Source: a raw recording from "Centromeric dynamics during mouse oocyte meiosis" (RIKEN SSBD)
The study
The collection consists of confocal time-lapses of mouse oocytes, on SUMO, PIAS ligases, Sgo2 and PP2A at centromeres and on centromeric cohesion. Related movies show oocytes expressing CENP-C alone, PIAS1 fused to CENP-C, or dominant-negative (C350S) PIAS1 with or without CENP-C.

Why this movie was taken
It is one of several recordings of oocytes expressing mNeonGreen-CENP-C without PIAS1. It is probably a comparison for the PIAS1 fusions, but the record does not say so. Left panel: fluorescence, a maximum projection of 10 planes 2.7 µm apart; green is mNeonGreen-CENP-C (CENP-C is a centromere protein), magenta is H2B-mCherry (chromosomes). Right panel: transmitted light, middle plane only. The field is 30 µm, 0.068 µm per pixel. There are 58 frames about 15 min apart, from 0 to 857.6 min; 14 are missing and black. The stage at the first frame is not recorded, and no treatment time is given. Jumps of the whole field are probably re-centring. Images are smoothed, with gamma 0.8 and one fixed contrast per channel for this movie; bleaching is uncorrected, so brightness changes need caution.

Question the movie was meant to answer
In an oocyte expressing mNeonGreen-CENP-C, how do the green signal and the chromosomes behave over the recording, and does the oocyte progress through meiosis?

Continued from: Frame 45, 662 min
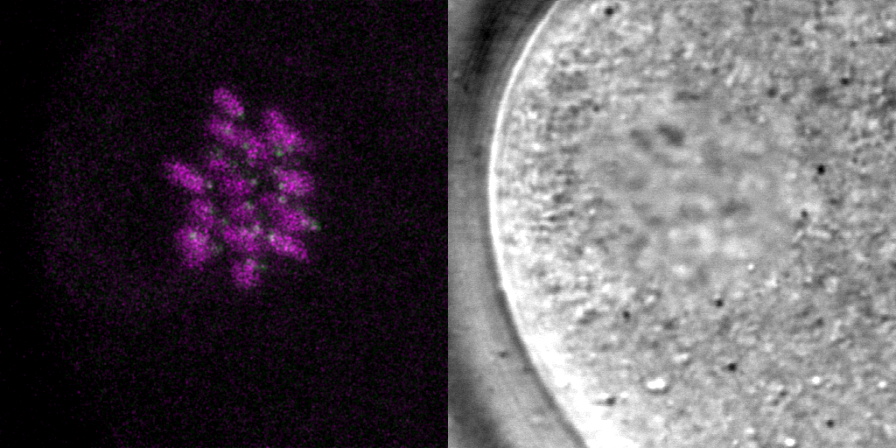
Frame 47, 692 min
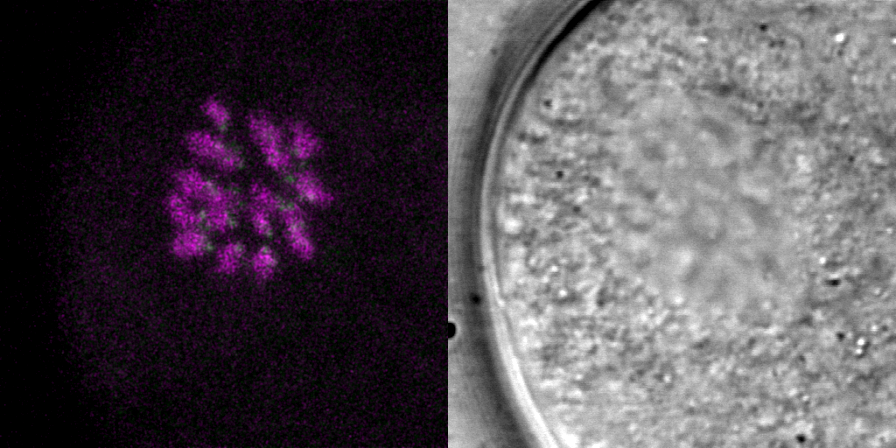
The oocyte is still holding in meiosis II, with its dyads regrouping but sister chromatids showing no sign of parting. By 677 min the dyads had spread into a well-spaced disc with about 20 bodies. By 692 min they have gathered into left and right groups with an open gap between them in the upper half, and overlap now leaves about 17-18 countable bodies. Microtubule attachments are probably still being adjusted, with some spindle tilt perhaps adding to the crowding.

The gap does not look like anaphase II. The groups still meet near the centre and below, and CENP-C dots lie along their inner sides, not at leading outer edges. However, early sister separation along the line of sight would be hard to see in this projection.

The dots are fainter and blurrier, but the chromosome outlines have softened too, so focus or depth is likelier than CENP-C loss. The nearest dyads remain about 7-8 µm from the visible cortex, showing no net approach.

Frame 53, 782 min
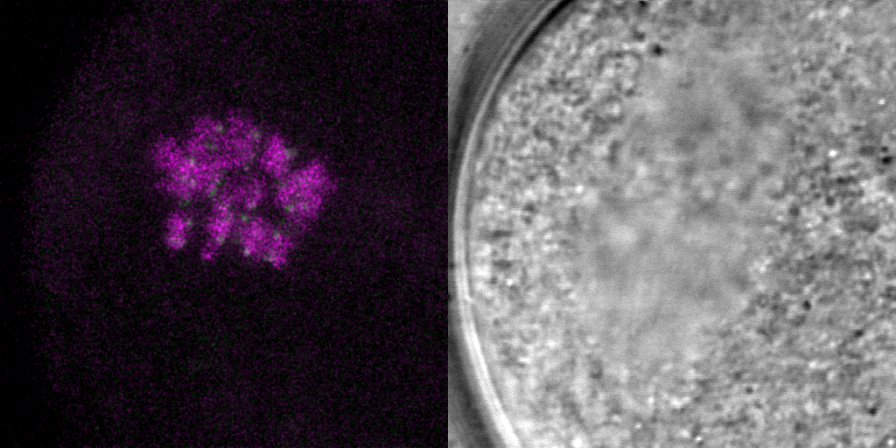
The oocyte's spindle has probably turned from a near-polar view toward a side view, with its dyads gathered only loosely around the equator. They crowded into a rounded cluster by 722 min, then by 752 min formed a band about 12 µm long and 8 µm thick. The organelle-poor zone became an oblong about 20 µm long, extending beyond both faces of the band and roughly parallel to the nearby oocyte edge, as expected for an unlabelled spindle crossed by its chromosomes.

By 782 min the dyads have loosened again to about 10 µm deep, and several project from one face. The zone is still elongated, so some dyads are probably moving off the equator, though partial tilting could contribute. This weakens the flat-plate reading at 662 min and favours incomplete alignment.

Faint CENP-C dots are scattered through the group, without two sets led apart, so anaphase II is not evident. Overlap prevents a reliable count. The nearest dyads remain about 8-9 µm from the visible cortex.

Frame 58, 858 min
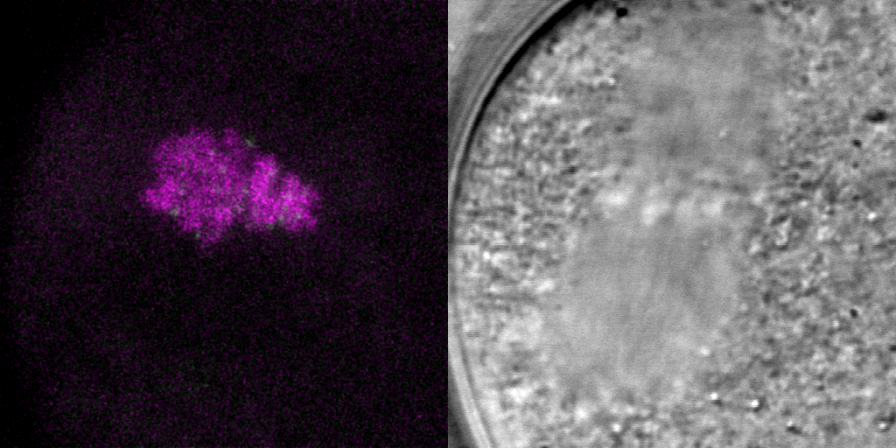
The oocyte ends the recording with its dyads gathered into a metaphase II-like plate, with no sign of anaphase II. The group flattened between 782 and 812 min, from about 10 to 7 µm deep. One or two dyads still projected from one face until 843 min, and by 858 min they had mostly merged into a band about 12 µm long. In transmitted light a row of bodies crosses the middle of the elongated organelle-poor zone. Faint streaks run along that zone's long axis, probably spindle fibres, so the spindle is seen nearly side-on and roughly parallel to the nearby cortex, as reported for metaphase II-arrested mouse oocytes (PMC8448345).

Balanced pulling on sister kinetochores has probably brought stragglers to the equator, which makes the loosening at 782 min look temporary. The band is still 5-8 µm thick in projection, so tilt or incomplete alignment remains possible. CENP-C dots are scattered and too overlapped to show sister biorientation. They have faded through meiosis II while H2B brightened, so depth alone does not explain it; bleaching or gradual loss could.

The dyads remain about 9 µm from the cortex. This oocyte therefore completed meiosis I and is holding in meiosis II, consistent with normal arrest, although arrest itself was not tested.

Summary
In meiosis I, kinetochores pull homologues apart after arm cohesion is cut, while protected centromeric cohesion keeps sister chromatids together. At 0 min the oocyte's condensed chromosomes carried CENP-C along their arms. By 15 min bivalents had compacted and centromeric dots stood out, and by 45 min they formed a belt with many CENP-C ends inward, probably around an unlabelled spindle. The arms lost CENP-C steadily, and the belt broke up from 135 min. By 196-256 min many bivalents were stretched with CENP-C at opposite ends, consistent with biorientation; they gathered mainly between 301 and 331 min and formed a crooked band by 346 min. Anaphase I fell between 346 and 376 min. CENP-C then coated the retained chromatin, and a large polar body with its own chromosomes was visible at 451 min. Without forming a nucleus, the oocyte entered meiosis II. Roughly 20 probable dyads reorganised from 481 min, loosened around 782 min, and formed a metaphase II-like band by 858 min, with no anaphase II.

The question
The movie answers this largely but not completely. The oocyte does progress: it completes meiosis I and holds in meiosis II. The two chromosome sets and bounded polar body at 451 min show division, and the dyads at 481 and 647 min show meiosis II. CENP-C persists as centromeric dots, while it coats the arms strongly in early prometaphase I, fading over about four hours, and again around telophase I (376-406 min). The dots fade by roughly 40% from 481 to 858 min while H2B brightens, so bleaching or gradual loss is likelier than depth. The cut itself, accurate segregation, sister biorientation and true arrest are not shown. Two sibling CENP-C oocytes (L18, L21) also extrude a polar body, with anaphase I at about 617 and 376 min, but without uninjected controls these cannot establish whether tagged CENP-C alters timing.

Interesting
1. CENP-C leaves the arms in prometaphase I, returns at telophase I and leaves again by 451 min. I am fairly sure of the cycle, because its ratio to H2B falls, rises and falls again, and both siblings repeat it. The cause is unsure. Excess protein may bind chromatin when CDK1 activity is low, but in the siblings' intact nuclei, where CDK1 should also be low, CENP-C sits mainly in dots and the coating appears only once the nucleus has broken down. Compaction or access to a cytoplasmic pool may matter too. Test: antibody staining of endogenous CENP-C, lower expression, and CDK1 inhibition.

2. Anaphase I followed a crooked, incompletely aligned band within 30 min. The checkpoint may tolerate imperfect alignment, as a few misaligned chromosomes evoke only a weak response in mouse oocytes (PMC3898714), or a plate may have formed between frames. Confidence is low. Test: one-minute imaging with labelled tubulin and Mad2, plus chromosome counts in the egg.

3. The meiosis II chromosomes repeatedly crowd and reopen, ending about 9 µm from the visible cortex. This could reflect a rocking spindle. Mouse metaphase II spindles are held close and parallel to the cortex (PMC8448345); the final side-on spindle here is indeed roughly parallel, and sibling L21 ends with its chromosomes about 6 µm away. Rocking is moderately likely; weak anchoring is a guess, as depth was not measured. Test: full-depth imaging of tubulin and cortical actin, with Arp2/3 inhibition and uninjected controls.

